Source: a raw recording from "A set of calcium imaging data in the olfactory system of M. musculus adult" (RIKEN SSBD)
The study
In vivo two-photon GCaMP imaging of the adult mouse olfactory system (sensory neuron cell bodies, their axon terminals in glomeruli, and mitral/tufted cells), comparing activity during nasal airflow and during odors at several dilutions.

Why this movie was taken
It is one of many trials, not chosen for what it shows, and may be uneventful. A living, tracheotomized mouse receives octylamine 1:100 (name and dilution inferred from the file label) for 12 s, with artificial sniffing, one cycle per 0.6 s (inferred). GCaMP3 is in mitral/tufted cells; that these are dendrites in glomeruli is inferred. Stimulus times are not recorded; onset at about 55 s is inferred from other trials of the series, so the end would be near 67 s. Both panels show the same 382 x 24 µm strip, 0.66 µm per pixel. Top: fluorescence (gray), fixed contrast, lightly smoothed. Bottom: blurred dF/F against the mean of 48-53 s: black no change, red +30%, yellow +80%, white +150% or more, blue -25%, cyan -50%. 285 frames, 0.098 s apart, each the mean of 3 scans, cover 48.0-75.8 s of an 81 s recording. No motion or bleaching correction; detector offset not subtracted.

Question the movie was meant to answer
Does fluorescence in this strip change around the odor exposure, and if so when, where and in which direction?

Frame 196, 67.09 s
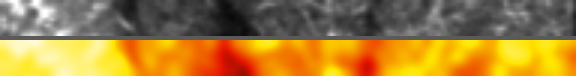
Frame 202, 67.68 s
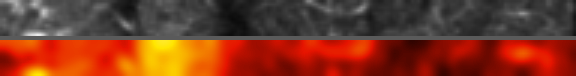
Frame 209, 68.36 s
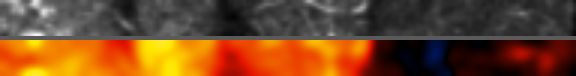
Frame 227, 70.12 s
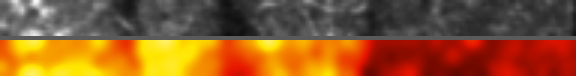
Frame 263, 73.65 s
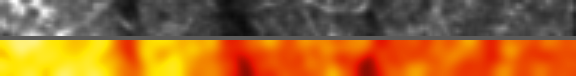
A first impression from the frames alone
One compact zone is recruited at odor offset and ends more active than during the odor. As the other regions lose calcium together (67.1-67.7 s), this zone rises to about +65-80%. It stays high with slow wander and reaches about +100% near 75 s, against about +25-65% during odor. The rise is compact, with a sharp edge at one gap, while during odor the whole area between the gaps was more evenly and weakly raised. The earlier notes report that two repeat trials also show higher calcium after offset, so chance is unlikely. Inference: an off-responding glomerulus released from lateral inhibition, a late sensory input, or self-sustained excitation among tufted cells. Nine seconds without decline is long for a simple rebound. Its start is uncertain: it begins near 67.0 s here and later in the repeats.

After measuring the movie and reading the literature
One smell-map zone brightens after the odor ends
In one field of a mouse olfactory bulb, a sharply bounded 55-micrometer zone was on average more active for at least 7 s after a 12-second odor than during it, in 3 of 3 trials, with weaker sniff rhythm than its neighbors; the cause is untested.

The tests that would settle the cause could not be run: there are no air-only trials, valve times, other dilutions or sensory terminal images. What follows is a well-repeated observation from one field, with an inferred explanation.

When the odor stops, most of this strip of mouse olfactory bulb loses calcium within a second. One of its four broad regions does the opposite in 3 of 3 trials. It is about 55 µm wide with the same left edge each time, and all 264 of its pixels are higher after odor than during it. Its mean was +37, +38 and +24% during odor and +73, +83 and +69% at 72-76 s. Every half-second bin from 68.5 to 75.5 s exceeds its odor mean in all trials; in the main movie 11 of 14 exceed its highest odor bin, because it dips near 71 s.

Artefact is unlikely. Pattern and position are stable, saturation is negligible, and the step survives subtraction of haze from either neighboring gap. Averaging and blur could not reverse the direction of one region. The excerpt ends before any decay, and there is no second label.

Several measurements go against a simple release story. The zone was above baseline during odor and already ramping. Its rise starts at 67.97, 67.09 and 68.36 s, while its neighbors reach half-fall at 67.5-67.7 s; in the main movie it leads them. Left and middle regions also stay above baseline, so some after-effect or residual odor is general.

The zone's sniff rhythm is weak: after odor 0.003-0.028 of its mean signal, against 0.064-0.148 elsewhere. It is not absent in raw T1 data, and haze may supply part of it. This leans against direct sniff-driven input but does not exclude it.

My best guess, about 45%, is an OFF-type response: relief of odor-driven inhibition with continuing weak excitation. Residual amine acting on a sensitive, non-monotonic glomerulus (PMC11908152) and slow network excitation remain open. PMC8059884 finds little evidence for lateral suppression.

Off-responses in the bulb are known. The nearest paper I opened, PMC4219419, reports occasional mitral-cell off-responses and none in almost 1000 external tufted cell-odor pairs; PMC3578271 shows transient OFF responses in juxtaglomerular cells. What is left as new is a whole compartment holding its highest mean level for at least 7 s after odor. The source paper and a likely precedent could not be read, so even that is provisional. I rate it a real, new case of a known kind.

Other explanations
1. Residual low concentration of a sticky amine exciting a sensitive glomerulus that is non-monotonic in concentration (about 20%). For: left and right regions climb again after 68 s with sniff locking; such glomeruli are reported (PMC11908152). Against: Z1 has weak sniff rhythm after odor. Not decisive, since slow or saturated input would also look smooth.

2. Slow network excitation (tufted bursting, centrifugal state) triggered by the odor but not by its removal (about 18%). For: ramp during odor, start varying by 1.3 s, slow fluctuations uncorrelated across trials. Against: the step near offset exceeds every odor-period step in 3 of 3 trials.

3. Late or slow sensory input (about 8%). For: late growth in T2 and T3. Against: weak sniff rhythm; terminals not imaged.

4. Focus change, haze or processing artefact (about 5%). Against: pattern correlation 0.95-0.98, shifts at most 0.15 raw pixel in Z1, step kept after haze subtraction. A second label is missing.

5. Chance slow activity (about 4%). Z1 wanders at baseline, but much less, and 3 of 3 trials agree.

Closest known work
NEAREST OPENED: PMC4219419, two-photon odor responses by cell type in mouse bulb. Same: mitral cells occasionally show off-responses, and some responses rise throughout a long stimulus. Differs: cells rather than a compartment; no off-responses in almost 1000 external tufted cell-odor pairs. Left as new, if the inaccessible papers do not have it: a whole compartment with weak sniff rhythm holding its highest mean level for 7 s after odor.

PMC3578271 (opened): juxtaglomerular OFF calcium responses that follow stimulus duration. Differs: single cells, transient.

PMC6397952 (opened): some mitral/tufted cells signal concentration decrements. Differs: spikes, single-sniff time scale.

PMC11908152 (opened): non-monotonic mitral/tufted glomeruli attributed to interglomerular inhibition; no off-response passage was found.

PMC8059884 (opened): some glutamate signals onto mitral/tufted dendrites return slowly after offset; little evidence for lateral suppression.

PMC3610170 (opened): in awake mice offset responses can come from sniff bursts; unlikely here since neighbors keep about 1.66 Hz.

PMC8127944 (opened): includes 1 s after plume end because inhibition can give rebound excitation.

PMC3761593 (odor afterimage): not openable; by title the likeliest precedent for lasting post-odor activity.

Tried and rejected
Haze (two gap subtractions): step stays in 3 of 3; the left-gap version probably over-subtracts, as it creates sniff rhythm of altered phase. Motion or focus: no sign within one label; the middle region shifts up to 0.25 raw pixel, Z1 at most 0.15. Saturation: about 0.05% of pixels. Continuation of the odor ramp: later level exceeds it in 3 of 3, though a nonlinear ramp is not excluded. Tight release by visible neighbors: not supported. Sniff rhythm fully absent: rejected, it is weak. Only Z1 active after odor: rejected, left and middle stay above baseline throughout, and the right region touches baseline in 3 of 16 half-second bins of T1 only.

PROCESSING: averaging three scans, 48 s start and blur cannot make a regional rise opposite to its neighbors; blur could soften edges by about 4 µm, and the excerpt ends before any decay, so duration is a lower bound. Display cuts affect sizes, not direction.

